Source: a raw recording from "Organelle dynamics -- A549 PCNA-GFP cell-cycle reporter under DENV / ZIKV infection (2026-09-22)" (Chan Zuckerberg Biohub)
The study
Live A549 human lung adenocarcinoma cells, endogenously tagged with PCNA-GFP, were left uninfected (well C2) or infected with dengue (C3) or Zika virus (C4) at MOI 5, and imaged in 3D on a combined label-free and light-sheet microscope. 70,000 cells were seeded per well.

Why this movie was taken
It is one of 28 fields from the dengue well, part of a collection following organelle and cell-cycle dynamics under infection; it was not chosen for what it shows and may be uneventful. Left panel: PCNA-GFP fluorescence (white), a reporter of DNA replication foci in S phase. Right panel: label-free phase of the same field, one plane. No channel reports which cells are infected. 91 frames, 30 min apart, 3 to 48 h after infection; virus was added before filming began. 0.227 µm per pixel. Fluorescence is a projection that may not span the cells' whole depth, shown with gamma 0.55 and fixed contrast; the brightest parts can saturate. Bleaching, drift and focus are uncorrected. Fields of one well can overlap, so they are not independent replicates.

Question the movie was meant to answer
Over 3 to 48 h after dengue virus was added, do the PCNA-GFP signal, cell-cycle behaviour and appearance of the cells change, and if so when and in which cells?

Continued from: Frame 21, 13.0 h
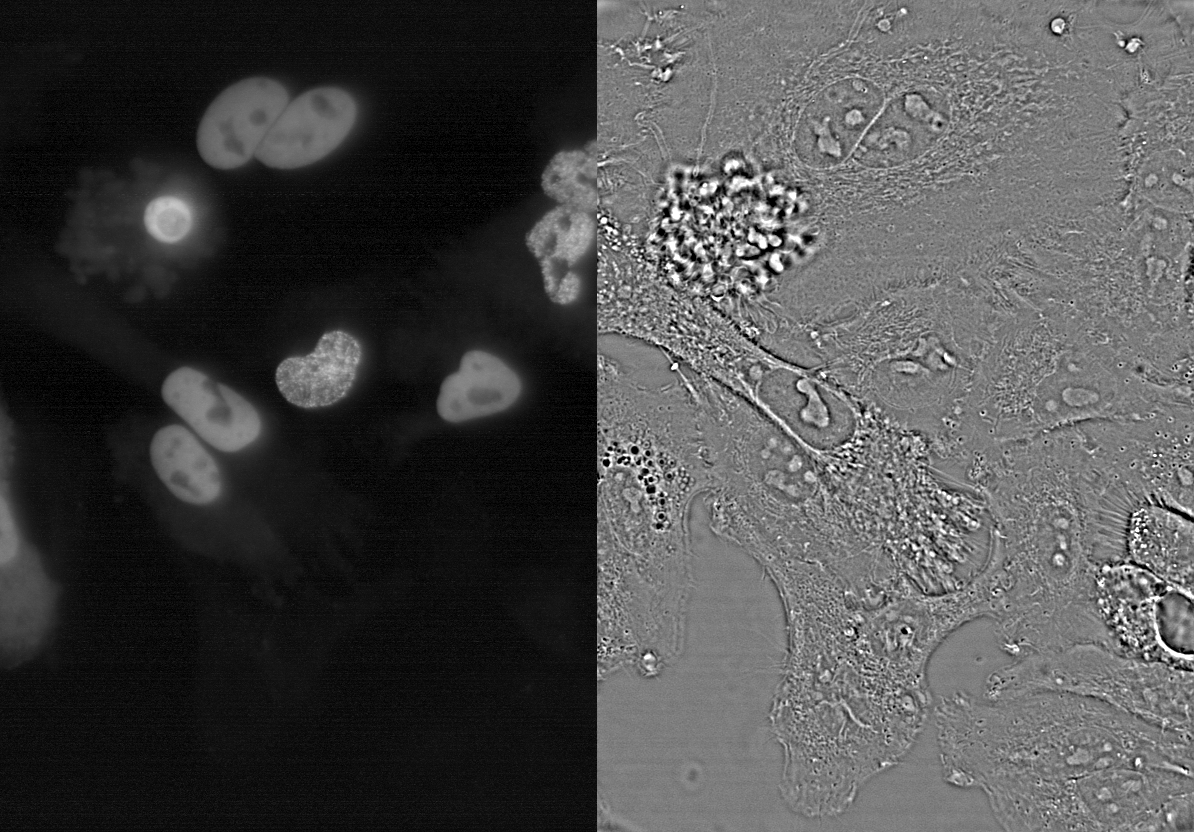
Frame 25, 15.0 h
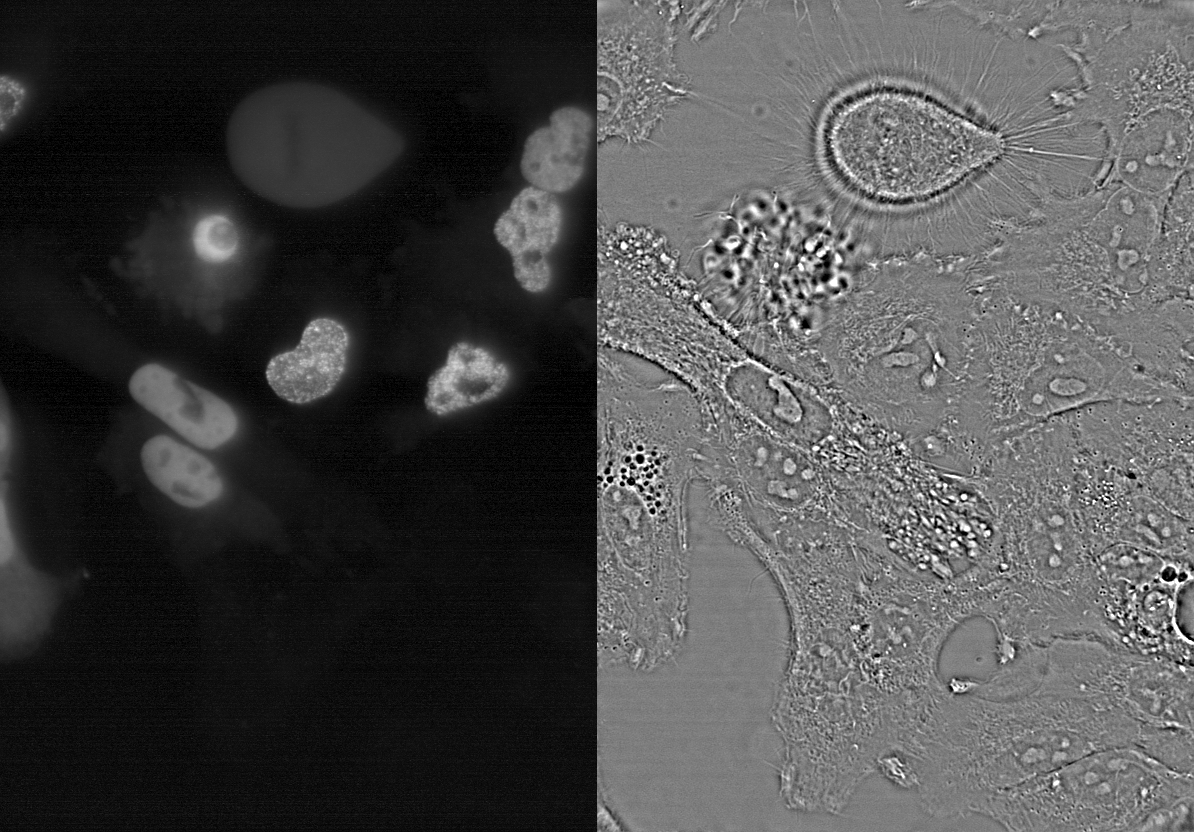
The binucleate cell has entered mitosis, about 4 h after finishing S, which confirms the G2 reading. At 14.5 h its two nuclei were still intact, but their nucleolar shadows had faded, suggesting prophase. By 15.0 h the cell has rounded into a teardrop held by retraction fibres, and its PCNA fills the whole body at low, even intensity, as expected after envelope breakdown. A single dark band crosses it, probably both chromosome sets excluding PCNA on one shared metaphase plate. If so, division could yield two mononucleate polyploid daughters.

The triangular nucleus entered S between 13.0 and 13.5 h, with bright scattered foci that have since grown denser. The kidney-shaped nucleus is still replicating after about 8.5 h. In the apoptotic cell, nuclear PCNA has gone from ring to crescent. The contracted cell at the right edge is no longer rounded, arguing against early death, though I cannot identify daughters. Neither S entry nor mitotic entry is generally blocked at 15 h.

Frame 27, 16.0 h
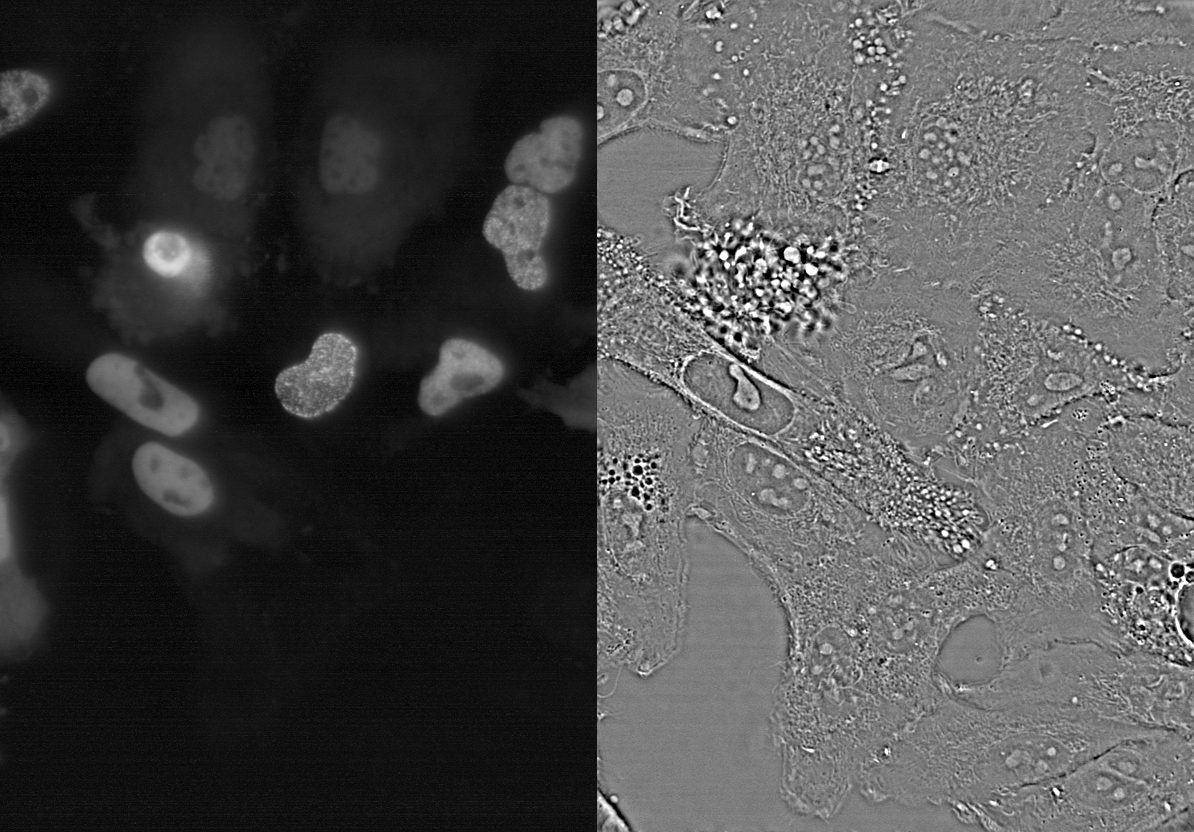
The binucleate cell has divided into two daughters, each with one nucleus, which supports the shared metaphase plate inferred at 15.0 h. By 15.5 h two blebbing halves were joined at a narrow waist, with PCNA still diffuse. By 16.0 h both have flattened, and PCNA is weakly concentrated in one large nucleus each, consistent with envelope reassembly and early re-import. The lumpy outlines and many nucleoli fit pooled chromosome sets, although PCNA cannot measure ploidy.

The triangular nucleus lost its coarse foci by 15.5 h and is smooth at 16.0 h. Roughly 2 to 2.5 h is very short for a whole S phase, so fine replication sites may now be unresolved, or replication may have stalled; my earlier "entered S" call is less secure. The kidney-shaped nucleus keeps replicating, now with a stronger rim, suggesting progress into mid S.

At the right edge, a cell with retraction fibres and diffuse PCNA at 15.5 h is spreading by 16.0 h, possibly after mitosis. Division can clearly still be completed in this dengue-exposed well.

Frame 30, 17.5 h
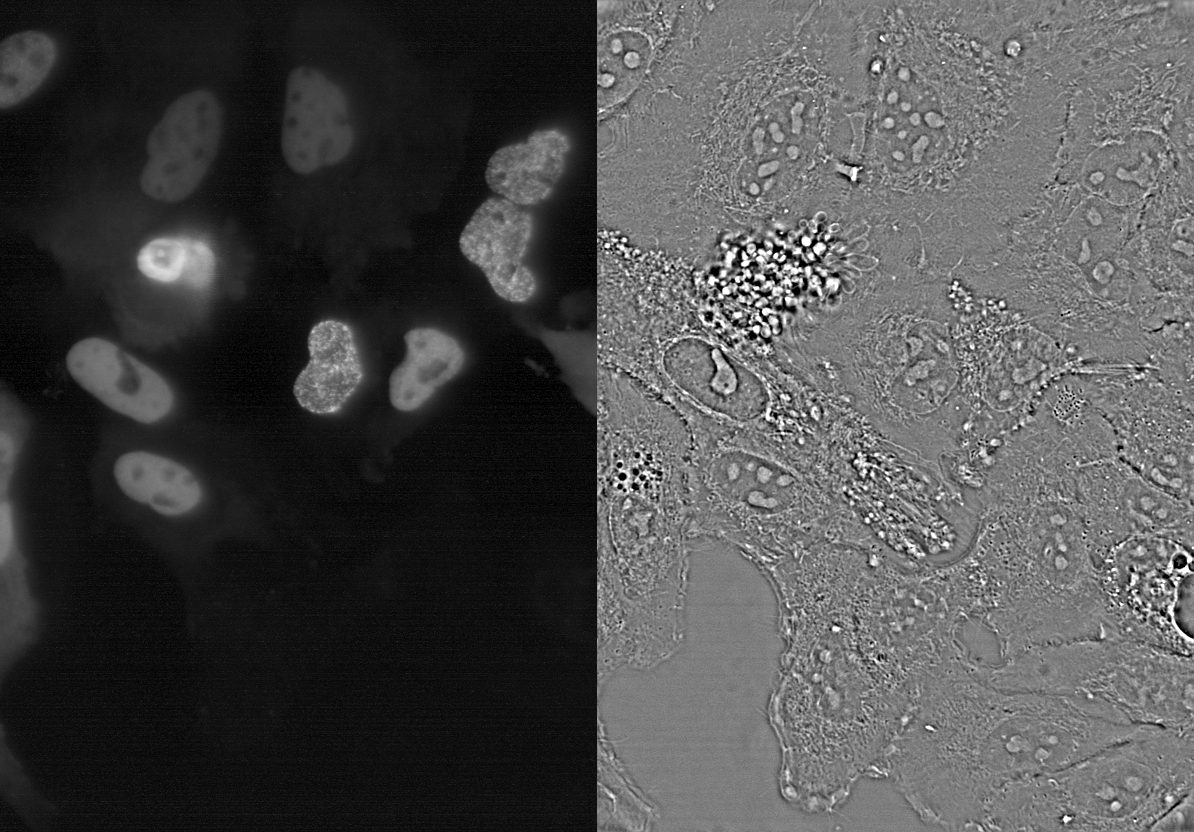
The nucleus just above the lobed one has brought PCNA back into foci. It was already speckled from about 10.5 to 14.5 h and went smooth from 15.0 to 16.0 h. Speckle returned at 16.5 h, with sharper foci by 17.5 h. This is therefore not a first S-phase entry: replication may have paused and resumed. The lobed nucleus beside it stayed focal throughout, so a field-wide focus change is unlikely. The nucleus at the upper left went the other way: its foci gave way to weaker, more even PCNA by about 17.0 h, possibly S-phase exit, though a pause like its neighbour's would look the same.

The two large daughters are settling into G1. Their nuclei have enlarged and concentrated PCNA while the cytoplasmic haze faded, consistent with continuing import, and their many nucleoli have become fewer and larger, probably by fusion. The left daughter has spread over the neighbouring gap. A refractile body between them may be the midbody.

The kidney-shaped nucleus keeps rim and interior foci about 11 h after entry, a long S phase, though one cell cannot implicate dengue. The triangular nucleus stays smooth, leaving its earlier foci unexplained. In the apoptotic cell, a second PCNA-bright mass has brightened beside the ring, so the nucleus that faded at 11.5 h may simply have been out of focus.

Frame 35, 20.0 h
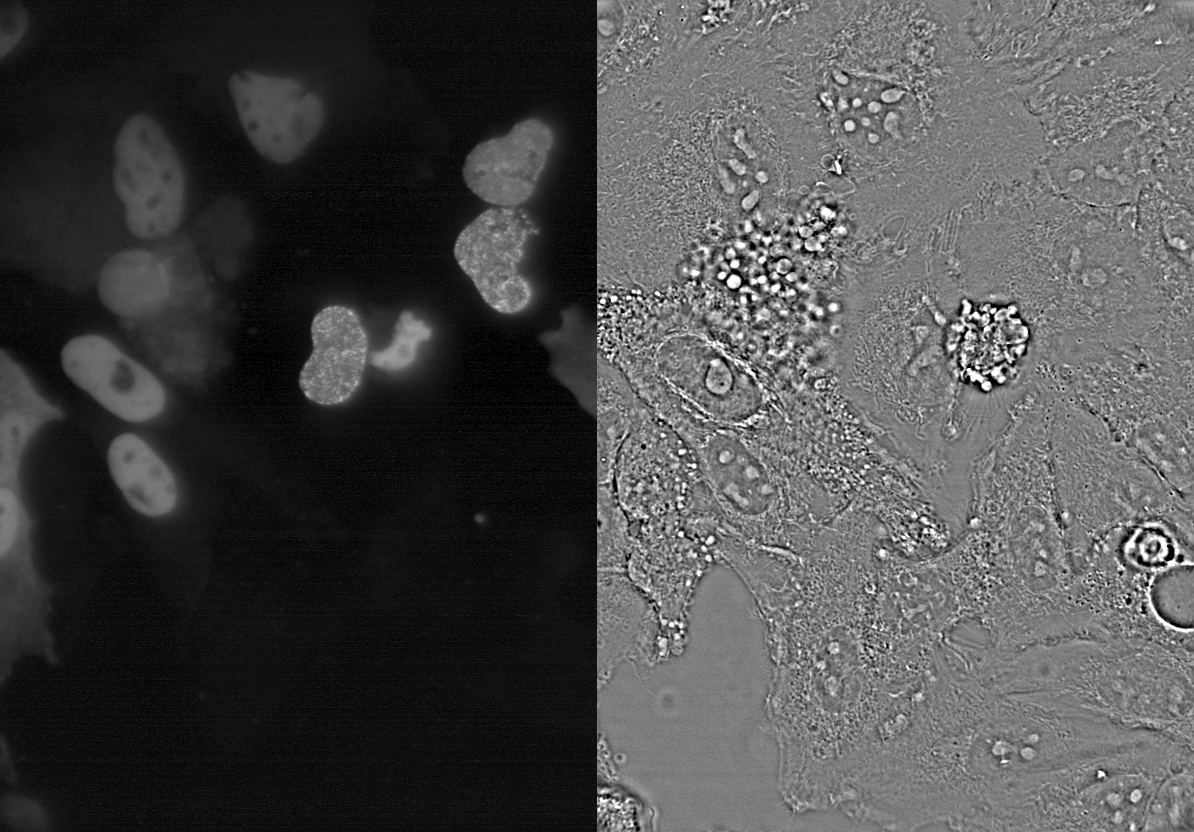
A second cell is dying, while the first apoptotic cell has lost membrane integrity. The cell with the triangular nucleus was spread at 19.5 h; by 20.0 h it is a tight ball of blebs with a shrunken, angular, brighter nucleus, most likely apoptosis. Over the same half hour the older corpse swells into looser blebs and its bright PCNA falls to a faint haze, as expected when a corpse no one has engulfed ruptures (secondary necrosis). Dengue could have caused the new death, but nothing marks that cell as infected.

The kidney-shaped nucleus lost its foci by 18.0 h, stayed smooth to 19.5 h, then regained dense foci at 20.0 h. Since the lobed nucleus stayed speckled throughout, a field-wide focus shift is unlikely; replication may have paused and resumed, though local focus remains possible. Smooth PCNA alone is therefore weaker evidence of S-phase exit than I implied earlier.

At the left edge, a PCNA-poor cell rounded by 19.0 h, split into two by 19.5 h and is respreading, so division continues at 20 h.

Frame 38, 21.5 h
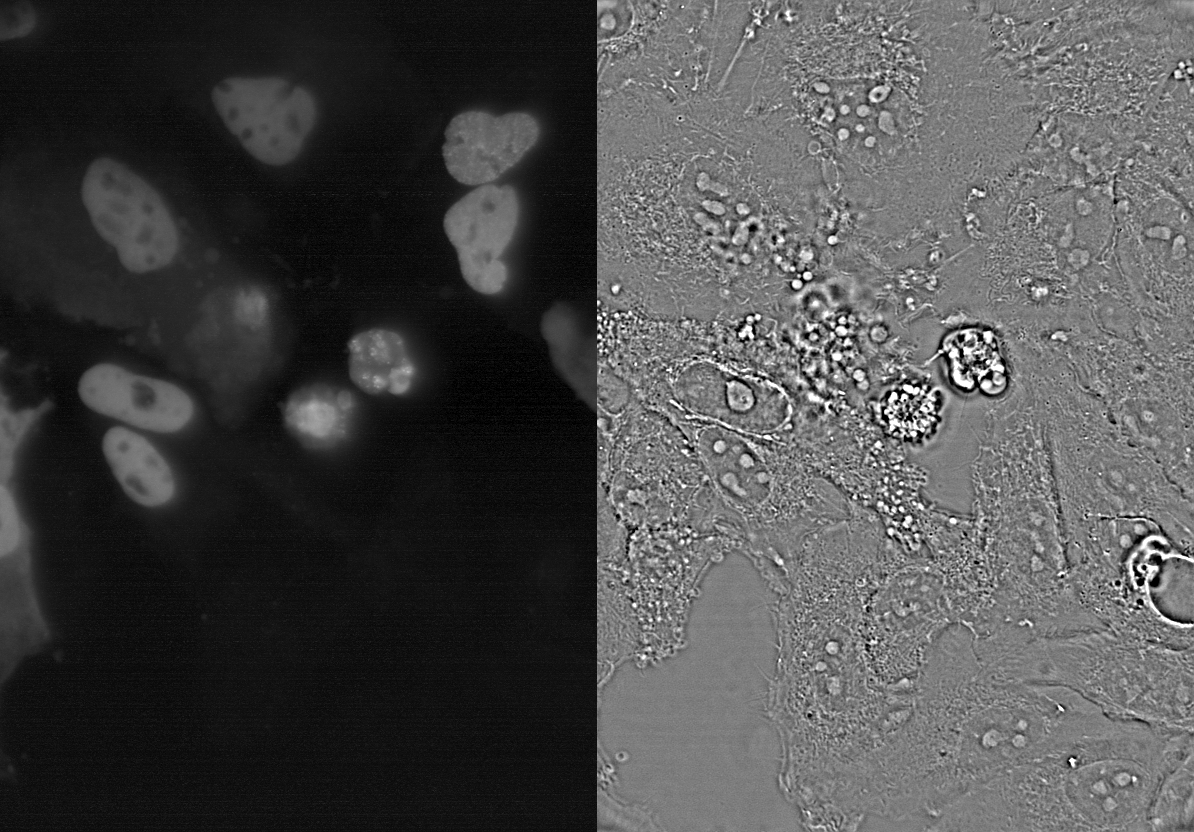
A third cell is dying beside the second, both most likely by apoptosis. The cell with the kidney-shaped nucleus was still spread at 20.0 h; by 20.5 h its body has contracted into blebs and its nucleus into a small, bright ball that still holds speckled PCNA, so it probably died with clamps loaded. Its refocusing half an hour earlier may have been pre-death damage or stress, since PCNA also loads at repair sites, or replication resuming just before collapse. In the adjacent dying cell, nuclear PCNA breaks into several bright bodies, consistent with nuclear fragmentation. Neighbours dying within an hour could share infection, local stress or light damage; the frames cannot separate these.

The lobed nucleus lost its foci between 20.0 and 21.0 h and is smooth at 21.5 h. The nucleus above smoothed over the same hour and is faintly speckled again at 21.5 h. The smooth nuclei nearby keep outlines as sharp as before, so a general focus shift is unlikely. After the kidney-shaped nucleus's pause, this smoothing cannot be taken as S-phase exit: two adjacent cells may have unloaded clamps together in response to a shared stress.

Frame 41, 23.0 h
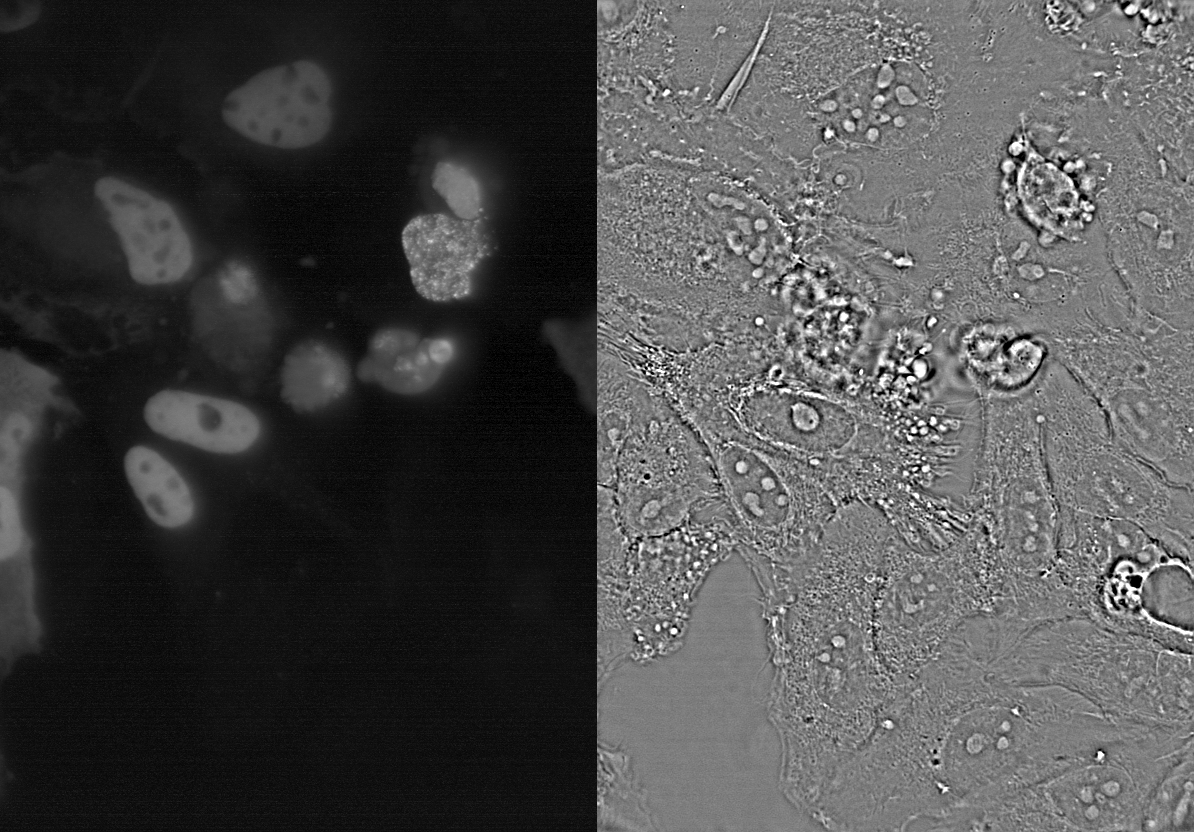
A fourth PCNA-positive cell is dying, most likely by apoptosis, while its neighbour has brought PCNA back into foci. The cell above the lobed nucleus was still spread and speckled at 22.5 h; by 23.0 h it is ringed with blebs and its nucleus is small, bright and smooth, so its clamps may have been released or its foci lost in the compaction.

The lobed nucleus regained speckle by 22.0 h and its foci have since sharpened, so the smooth interval was a pause of at most about 1.5 h. Replication may have resumed, but the kidney-shaped nucleus also refocused shortly before its cell collapsed, so damage or stress is possible; continued spreading would favour replication.

In the two earlier corpses, one nucleus is separating into rounded bodies while the other's PCNA spreads through its cell body, suggesting envelope leakage. Death is now clustering among cells that had shown S-phase-like foci, while the smooth nuclei, including both large daughters, stay intact. Infection could contribute, but so could replication stress or light damage.

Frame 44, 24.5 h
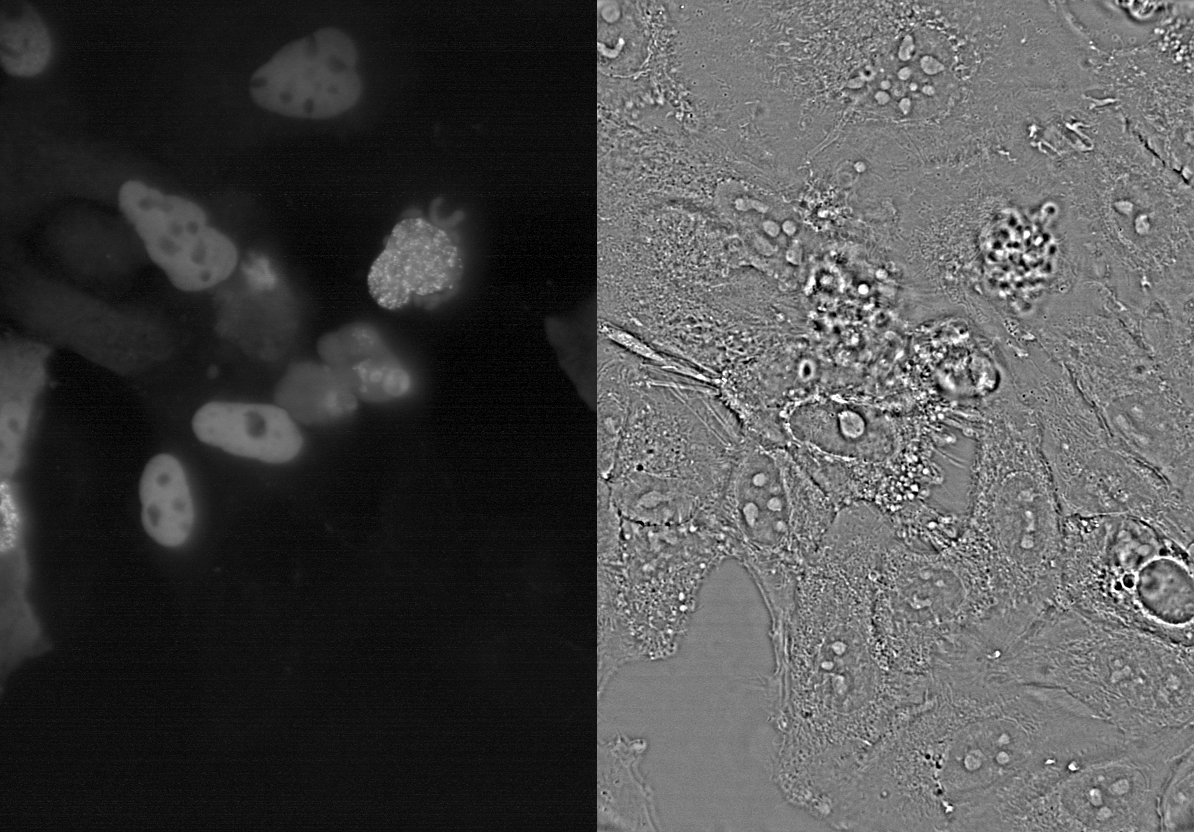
The fourth dying cell has lost its compact nuclear PCNA within about an hour. Its nucleus rounded further by 23.5 h, and by 24.0 h only faint, ragged signal filled a blebbed body, as expected if the nuclear envelope failed and PCNA leaked out. This strengthens the case for death.

The corpse now lies over or against the cell with the lobed nucleus. That nucleus has kept dense foci for about 2.5 h since refocusing and has not shrunk, which favours continuing replication over imminent collapse, though the overlying blebs obscure its cytoplasm. Engulfment of the corpse is possible but not shown.

At the left edge, a nucleus that looked smooth at 23.0 h gained bright foci by 23.5 h and keeps them at 24.5 h, suggesting S-phase entry about a day after virus was added, although the field edge cuts it. Both large daughters remain smooth, fitting G1 about 8 h after division. Older corpses have drawn together, perhaps pushed by moving neighbours. Replication thus persists beside death at 24.5 h.

